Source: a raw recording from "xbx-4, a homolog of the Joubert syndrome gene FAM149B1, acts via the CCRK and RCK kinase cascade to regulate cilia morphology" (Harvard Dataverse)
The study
The authors film GFP-tagged XBX-4, the worm homolog of the Joubert syndrome protein FAM149B1, in sensory cilia of live wild-type and dyf-18 mutant worms (DYF-18 is the CCRK kinase). Recordings cover AWA, amphid (head) and phasmid (tail) cilia.

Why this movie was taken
It is one of many time-lapses collected for kymographs and particle velocities; the deposit also includes recordings filed as not moving or discarded, so movement should not be assumed. This one shows the tail of a dyf-18 mutant at the phasmid cilia. Grey is XBX-4::GFP from the xbx-4 promoter (promoter and tag order inferred from the file name); dendrites and tissue autofluorescence may also appear. Single plane, one channel (488 nm), 512 x 512 px, 0.133 µm per pixel; 237 frames, 0.302 s apart, 0 to 71.3 s, each the mean of 3 raw frames. Gamma 0.5, slight smoothing, no bleach correction; brightest spots may clip. Probably motion-aligned: shifting black edges and whole-image jumps or rotations can be artefacts. No stimulus is recorded; age, immobilisation and body orientation are unknown.

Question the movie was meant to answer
Where is XBX-4::GFP in dyf-18 mutant phasmid cilia, and do any particles move along them, in which direction and how fast?

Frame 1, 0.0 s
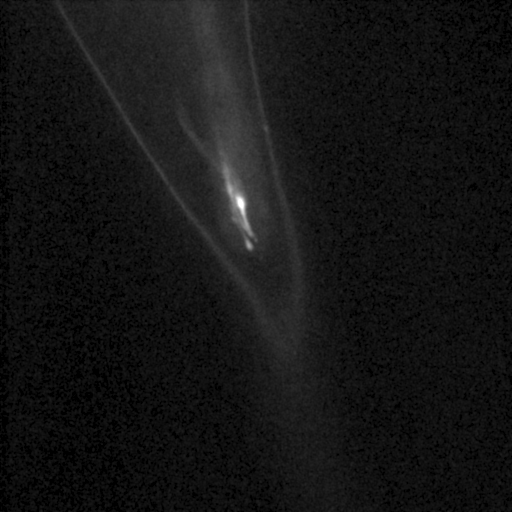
The phasmids are paired chemosensory organs in the worm's tail. On each side, the PHA and PHB neurons send dendrites backward, and each ends in a rod-like cilium inside a channel built by sheath and socket glia. In wild-type worms, kinesin-II and OSM-3 carry intraflagellar transport (IFT) trains toward the ciliary tip, and dynein returns them to the base. DYF-18/CCRK belongs to a kinase pathway, with the MAK-family kinase DYF-5, that helps control ciliary length, microtubules and the handover between motors. The movie asks where XBX-4 settles without DYF-18, and whether any of it moves like IFT cargo.

At the start, XBX-4::GFP is concentrated in one phasmid bundle inside the tapering tail, so losing DYF-18 has not abolished its enrichment there. The strongest pool is a swelling, probably at a ciliary base, with at least two slender processes running about 6 µm tailward from it, most likely cilia. One ends in a small bright bulb, which could be tip accumulation or part of a neighbouring cilium in this single plane. A dim process joining from the head side is probably a dendrite, while the faint tail outline and midline haze are likely autofluorescence. Transport cannot be judged from one frame.

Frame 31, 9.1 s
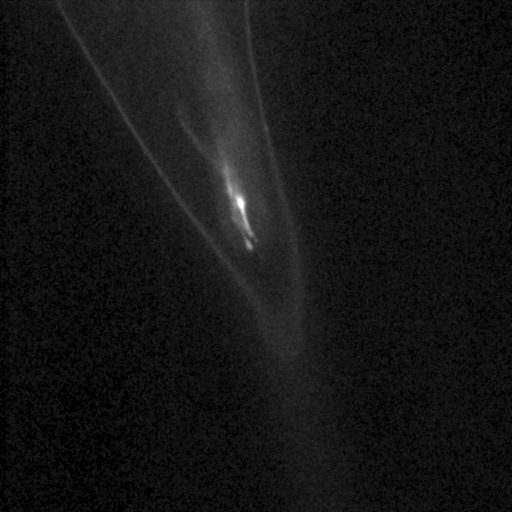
XBX-4::GFP holds the same distribution over these 9 s. The basal swelling stays the strongest pool, the processes running tailward from it keep their length, and the small bulb remains at the distal end. A steady pool like this could be XBX-4 retained at the base, or molecules entering and leaving at matched rates; total brightness cannot separate the two.

The thinner process leads toward the bulb throughout, which favours the bulb being that process's own tip. The small differences in how continuous or beaded the ciliary ends look are no larger than those between neighbouring frames, so they do not report XBX-4 redistributing.

No spot can be followed from base to tip or back. In wild-type worms, IFT trains moving at about 0.7 to 1.2 µm/s would cross 6 µm in roughly 5 to 9 s, but faint or slower trains could be hidden by the bright static signal, so transport remains unresolved.

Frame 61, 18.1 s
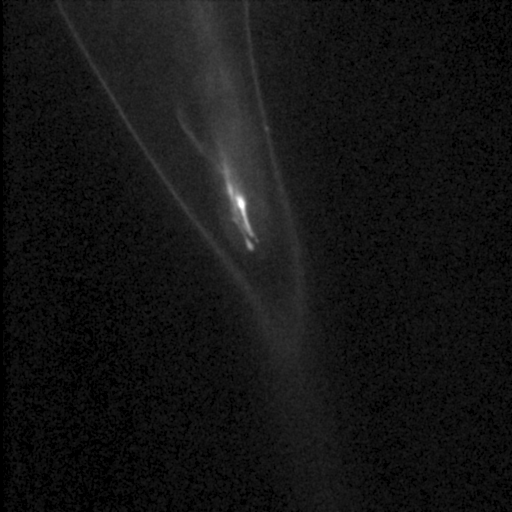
XBX-4::GFP again keeps its distribution. After 18 s, the basal swelling is still the strongest pool, the tailward processes have not changed length, and the distal bulb persists. That stability argues against rapid net loading or emptying of these cilia, but a balanced exchange of molecules would look the same.

A second bright strand lies beside the swelling, extends headward and meets the dim dendrite. It is probably the distal dendrite and ciliary base of the other phasmid neuron, so PHA and PHB would each supply one process from slightly staggered bases. The thinner process still leads toward the bulb as before, so the bulb may be its tip, although overlapping processes in a single plane leave this open.

No spot can be followed along a process in either direction. XBX-4 clearly occupies these mutant cilia, but whether motors carry it there remains open.

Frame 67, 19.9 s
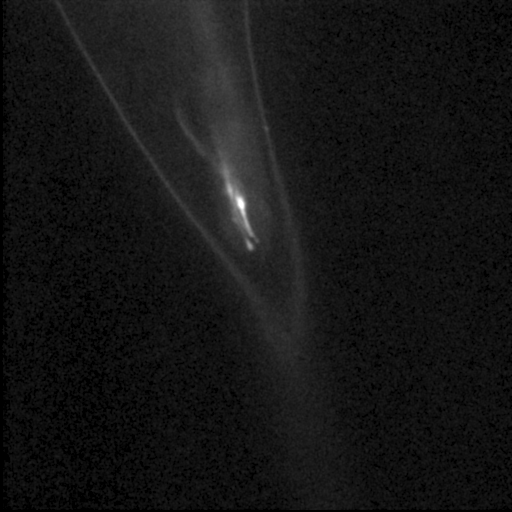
XBX-4::GFP stays where it was over these 1.8 s. The basal swelling remains the strongest pool, the cilia-like processes keep their length, and the distal bulb neither advances nor retreats. The bulb is therefore not a passing train at wild-type IFT speed, which would have moved about 1.3 to 2.2 µm. It more likely marks XBX-4 held at a ciliary end, or a local pool whose molecules turn over without changing its position.

No separate spot moves along either process. The interval is shorter than a full base-to-tip trip, so it argues only against a bright, isolated train passing at that time. Dim or slow particles could still be lost in the steady signal. The strand beside the swelling looks slightly more distinct, but the dendrite and tail outline also change subtly, so a small shift in focus or posture explains this better than XBX-4 being redistributed.

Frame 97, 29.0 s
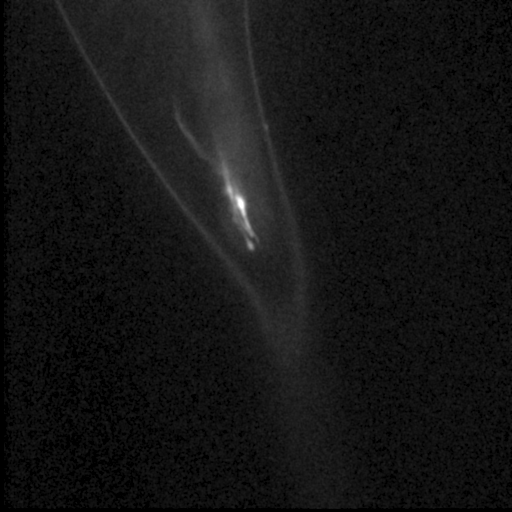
XBX-4::GFP keeps the same steady distribution for another 9 s, strongest at the basal swelling, weaker along the cilia-like processes and present in the distal bulb. The processes neither lengthen nor shorten, and the bulb stays at the far end, which strengthens the case for a persistent local pool.

The dim dendrite is now sharper and can be followed further headward, and it still leads toward the strand beside the swelling. This supports that strand being the distal dendrite and ciliary base of one phasmid neuron. XBX-4 remains much fainter in the dendrite than at the base, so the mutant still keeps this steep enrichment. The tail outline shifts too, so a slight focus or posture change explains the sharper dendrite better than new XBX-4 arriving.

The interval is long enough for a wild-type IFT train to cross a cilium, yet no spot can be followed in either direction. Faint or closely spaced trains could still be hidden in the static signal.

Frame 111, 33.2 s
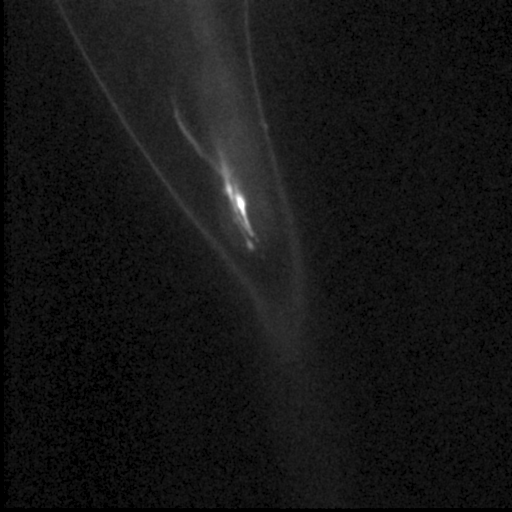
XBX-4::GFP stays in the same places until about 33 s, when the tail shifts abruptly through the focal plane and shows more clearly how the two neurons probably fit together. The dendrite now runs almost unbroken into the strand beside the main swelling, where a second, smaller swelling stands out about 2 µm headward of the first. This strengthens the reading of two staggered ciliary bases, probably one each for PHA and PHB, both enriched in XBX-4.

The second swelling brightens by about a third within the last 0.6 s while the distal bulb loses about a quarter of its signal. It would be tempting to read this as XBX-4 returning from tip to base, but both begin together, no spot crosses the space between them, and the tail outline dims in the same frames. A sudden change of focus or posture explains all of these at once.

A wild-type IFT train would cover roughly 3 to 5 µm in these 4 s. No such run can be followed, though faint trains could still be hidden.

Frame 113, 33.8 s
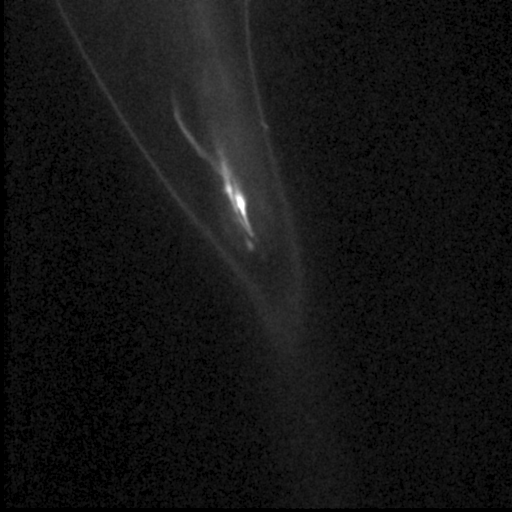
The sudden tilt or focus change that began just before this interval now runs nearly to its end, so XBX-4::GFP changes in apparent strength without changing place. Both probable ciliary bases brighten further, the more headward one by about an eighth, while the bulb loses almost another fifth. The fine end of the brighter process fades too, and the tail outline dims with it.

The bulb and the faint outer strand leading to it dim together, which suggests that they lie at the same depth and are leaving the plane, while the inner process running tailward from the headward base becomes easier to see. XBX-4 moving from tips to bases would need to cross up to 6 µm in about a second, several times faster than wild-type IFT, and no spot makes that trip.

The dendrite still joins the headward base and stays much dimmer than it. Because focus dominates these 0.6 s, they add no evidence for or against transport.

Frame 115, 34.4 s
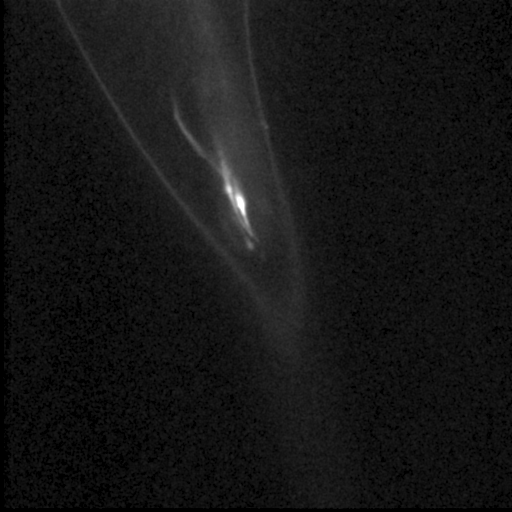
The tail settles into its new position over these 0.6 s, and XBX-4::GFP stays in the same places: both probable ciliary bases remain bright, the dendrite stays far dimmer, and the bulb holds its position at the ciliary end. The headward base gains only a few percent more and the bulb none, so the shift that began about 33 s is almost over. XBX-4 has not visibly been redistributed between them.

The brighter process's faint end is just detectable beside the bulb. It is now so dim that its strength differs by this much between neighbouring frames, so it gives no sign of the cilium growing or of cargo arriving.

The new plane separates three strands: the brighter process from the main swelling, an inner process from the headward base that approaches it near the tip, and a faint outer strand toward the bulb. The bulb's owner is therefore still uncertain; the outer strand could belong to one of these two neurons or to the phasmid of the other side. Transport remains unresolved.

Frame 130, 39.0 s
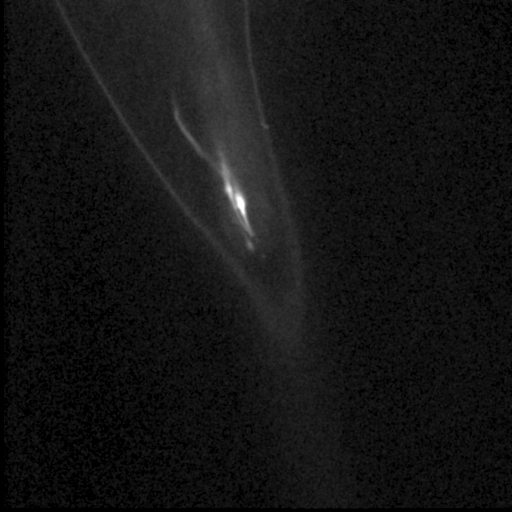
Some XBX-4::GFP now visibly moves. Along the inner process leading from the headward base, two faint brighter patches separated by a dimmer gap creep toward the tip. The leading patch goes from about 4.9 to 5.6 µm beyond that base between 36.2 and 38.7 s, while the second follows about 2 µm behind. At roughly 0.2 to 0.3 µm/s this is much slower than the wild-type anterograde IFT speeds of about 0.8 to 1.2 µm/s [PMC3112216]. Slow IFT trains carrying XBX-4 are a reasonable explanation, but without a labelled motor or train protein another slow movement of ciliary material is possible.

Most XBX-4 does not join in. Both probable bases stay bright, the dendrite stays far dimmer and the bulb keeps its place, with focus now steady. No patch can be followed back toward the base, and the brighter process shows no comparable run. The brighter process's faint end changes no more than neighbouring frames do, and its dim gap from the bulb still leaves the bulb's owner unsettled.

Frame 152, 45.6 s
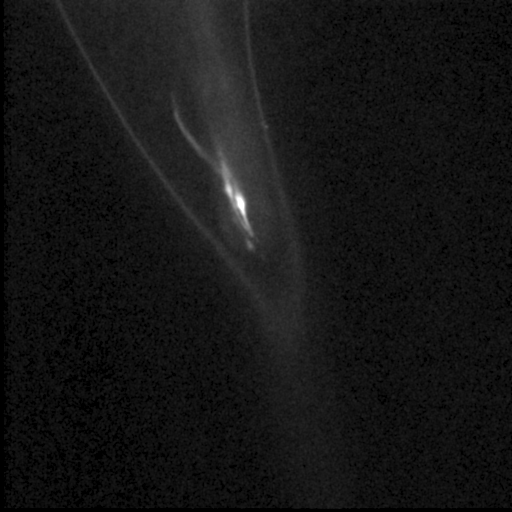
XBX-4::GFP continues to travel slowly toward the tip along the inner process. The second patch can be followed from about 3.5 to 5.3 µm beyond the headward base, at close to 0.26 µm/s, while the first reaches about 6.4 µm by 41.4 s and is then lost near the tip. They are only some 10 to 20% brighter than the process around them, which is why the steady signal hides them from casual view. A steady one-way course along one process fits cargo moved along the axoneme, perhaps on slow IFT trains, better than free diffusion.

The other pools stay put: both probable bases remain brightest, the processes keep their length, and the bulb holds its place. The brighter process shows no such slow run, and no train at wild-type speed stands out. Most visible XBX-4 is therefore held in place or exchanges locally while a small share moves. The dendrite still joins the headward base and remains far dimmer, so XBX-4 keeps its ciliary enrichment without DYF-18.

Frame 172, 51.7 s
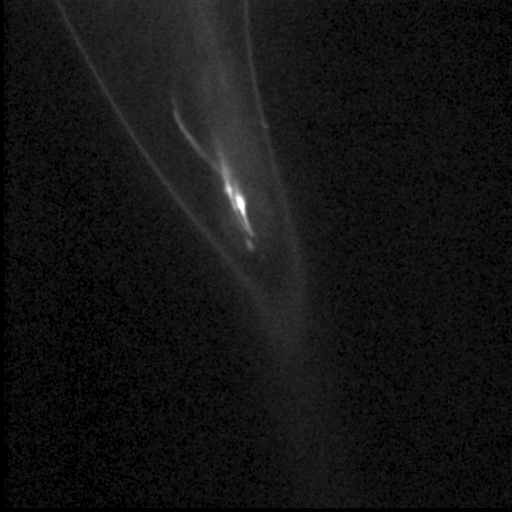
The slow XBX-4::GFP patch on the inner process reaches about 5.7 µm beyond the headward base by 47.1 s, still moving tailward at roughly the same speed, and then can no longer be followed. It may have dispersed, unloaded or merged with the signal where this process meets the brighter one; these frames cannot say which. No patch is seen returning toward the base.

Otherwise XBX-4 stays in its established pools: both probable bases remain brightest, the dendrite stays far dimmer, and the bulb keeps its place. The faint end of the brighter process is barely above the noise, so it gives no sign of ciliary shortening or unloading.

A wild-type IFT train would cover about 4.3 to 7.3 µm in this time, and none stands out. That does not mean that fast IFT has stopped in this mutant. No IFT motor or train protein is labelled here, so trains could be running with too little XBX-4 to stand out, while most XBX-4 is probably anchored or exchanges by diffusion.

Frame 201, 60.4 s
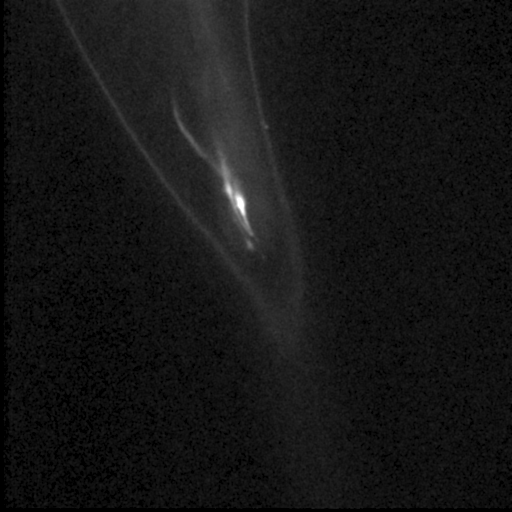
XBX-4::GFP remains in the same ciliary pools over these 8.7 s: both probable bases stay brightest and the dendrite far dimmer. A fainter patch may creep tailward along the inner process from about 53 s at roughly 0.2 µm/s, but it barely exceeds the background fluctuations, so it only weakly supports repeated slow transport. No train at wild-type speed, which would have covered about 6 to 10 µm, can be followed either way.

The bulb still lies beyond a dim gap with unchanged contrast, so its owner remains unsettled. A very dim speck lies roughly 2 to 3 µm tailward of the brighter process's end and has been detectable in nearly the same place since the focus changed near 33 s. If the speck belongs to that cilium, its distal segment extends beyond what is usually visible, so the 6 µm given earlier is best treated as a minimum. Loss of DYF-18 is known to lengthen cilia in other worm neurons [PMC9391949], but nothing here shows growth.

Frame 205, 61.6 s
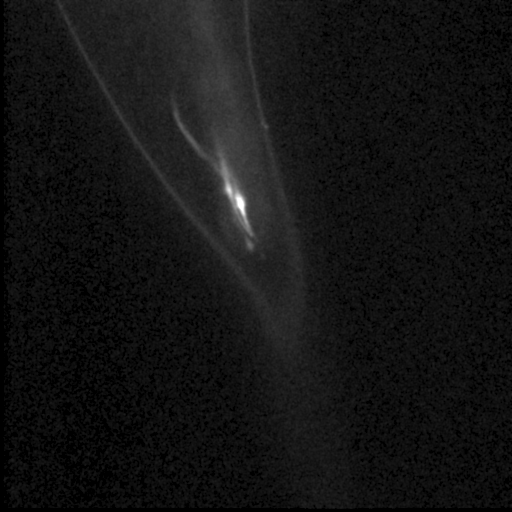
XBX-4::GFP stays in the same pools over these 1.2 s: both probable ciliary bases remain brightest, the dendrite far dimmer, and the bulb holds its place. The useful detail is the very dim speck beyond the brighter process, which is still visible within about 0.3 µm of its earlier position. A train at wild-type IFT speed would have moved roughly 0.8 to 1.4 µm. At the slow speed seen on the inner process, a patch would move only about 0.3 µm, so this interval alone cannot exclude slow cargo; the speck's fixed place since about 34 s does. A faint, stationary patch of XBX-4 fits better, perhaps at the end of a distal segment lying mostly outside the focal plane, although a fleck of autofluorescence remains possible.

No spot can be followed along either process here, and the interval is too short for a full base-to-tip trip, so it adds little about transport overall.

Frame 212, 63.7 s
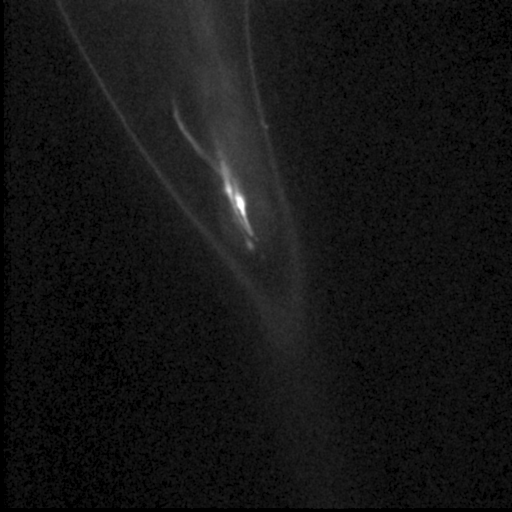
XBX-4::GFP stays in the same pools over these 2 s: both probable ciliary bases remain brightest, the dendrite stays far dimmer, and the bulb does not travel. The very dim speck beyond the brighter process is still barely detectable in nearly the same place. It has held that place for some 30 s, time enough for even the slow patches on the inner process to travel about 8 µm, so a stationary patch of XBX-4 or a fleck of autofluorescence fits better than running cargo.

The bulb, its gap from the processes and the brighter process's faint end differ from before by no more than neighbouring frames do, and focus is steady. There is therefore no sign of XBX-4 leaving or entering the ciliary ends. No spot can be followed securely in so short an interval, although dim or slow trains could still be hidden.

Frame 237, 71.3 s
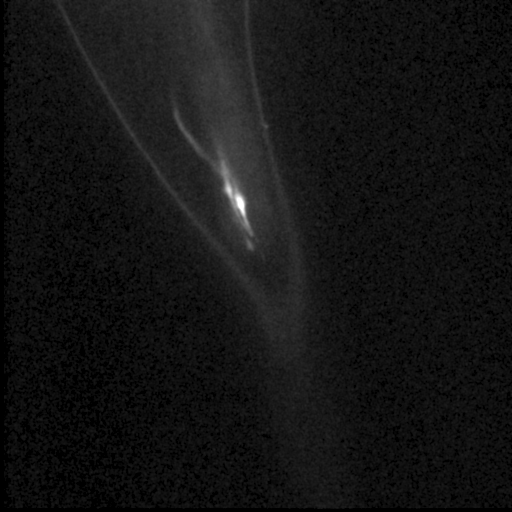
XBX-4::GFP ends the movie in the pools where it began: both probable ciliary bases remain brightest, the dendrite far dimmer, and the bulb in place at the ciliary end. A wild-type IFT train would cover about 5 to 9 µm in these 7.6 s, yet none can be followed toward the tip or back. A faint patch may again creep tailward along the inner process until about 67 s, but it is too close to the background to count on.

The very dim speck beyond the brighter process now looks like a short faint streak in the same place. This persistence favours a stationary stretch of distal cilium over running cargo, although autofluorescence remains possible. The bulb and the brighter process's faint end do not change beyond the noise.

Over 71 s, XBX-4 therefore stays enriched in these cilia without DYF-18. Most of it is anchored or exchanges without visible trains, but between about 35 and 47 s a small share moved tailward along the inner process at roughly 0.25 µm/s. No return toward the base was seen, and dim trains, or IFT carrying little XBX-4, cannot be excluded.

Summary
The phasmid neurons PHA and PHB send dendrites to the tail, each ending in a sensory cilium. In wild-type worms, kinesin-driven IFT trains run to the tip and dynein returns them. DYF-18, acting with the MAK kinase DYF-5, helps control this system. At 0.0 s in this dyf-18 mutant, XBX-4::GFP was strongest in a swelling that is probably a ciliary base, with weaker signal along slender tailward processes and in a distal bulb. The dendrite sharpened gradually from about 18 to 27 s. Near 33 s, within about a second, a second probable base about 2 µm headward became much clearer while the bulb lost about 40% of its signal and the tail outline dimmed; then everything held steady. A sudden focus or posture change explains this better than XBX-4 moving. From about 35 to 47 s, faint XBX-4 patches crept tailward along the inner process from the headward base at roughly 0.25 µm/s. The overall pattern persisted for 71 s, so most XBX-4 is retained or in balanced exchange.

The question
The movie answers this partly. Location is fairly clear: without DYF-18, XBX-4 is enriched at two probable ciliary bases, occupies the cilia and remains low in the dendrite. Movement is also seen, but it is slow and slight. At least two patches, some 10 to 20% brighter than their process, moved toward the tip at 0.26 to 0.27 µm/s, the longer run covering about 2 µm from 38.7 to 47.1 s. Fainter candidates at 53 to 60 and 60 to 67 s are uncertain, as is one at 19 to 26 s while the tissue was shifting. No return movement was found, nor any particle at wild-type IFT speed (anterograde about 0.8 to 1.2 µm/s, retrograde 1.1 to 1.35 µm/s [PMC3112216]), although ones about 10% above the local signal should have shown. Similar slow tailward streaks appear in two other dyf-18 recordings. Two wild-type recordings showed no clear slow run, but so few movies cannot show that DYF-18 loss causes it.

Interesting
1. XBX-4 moves tailward at about a third of the wild-type speed in the middle part of cilia. It may ride IFT trains slowed by losing DYF-18, or move with other ciliary material. I am fairly sure of the movement, unsure of its cause. Filming XBX-4 with a labelled IFT protein and each kinesin, in wild type and dyf-18, would test this.

2. The bulb, about 6 µm from the strongest base, shifts by no more than about 0.2 µm throughout and lies beyond a dim gap. XBX-4 may collect at a ciliary end. I am moderately sure the pool is real, but unsure which cilium owns it: it dimmed together with a faint outer strand, so it may lie at another depth. A faint fixed speck about 8 µm from that base could likewise mark a longer distal segment, or be autofluorescence. Z-stacks with an axonemal marker, then photobleaching the bulb, would test this.

3. The headward strand continues past the point where the curved dendrite joins, making a second, dimmer branch. It may be the other neuron's dendrite, with the two bases staggered. My confidence is moderate to low; the glia or the other side's neurons could contribute. PHA- and PHB-specific markers would identify each process and show whether their XBX-4 levels differ.

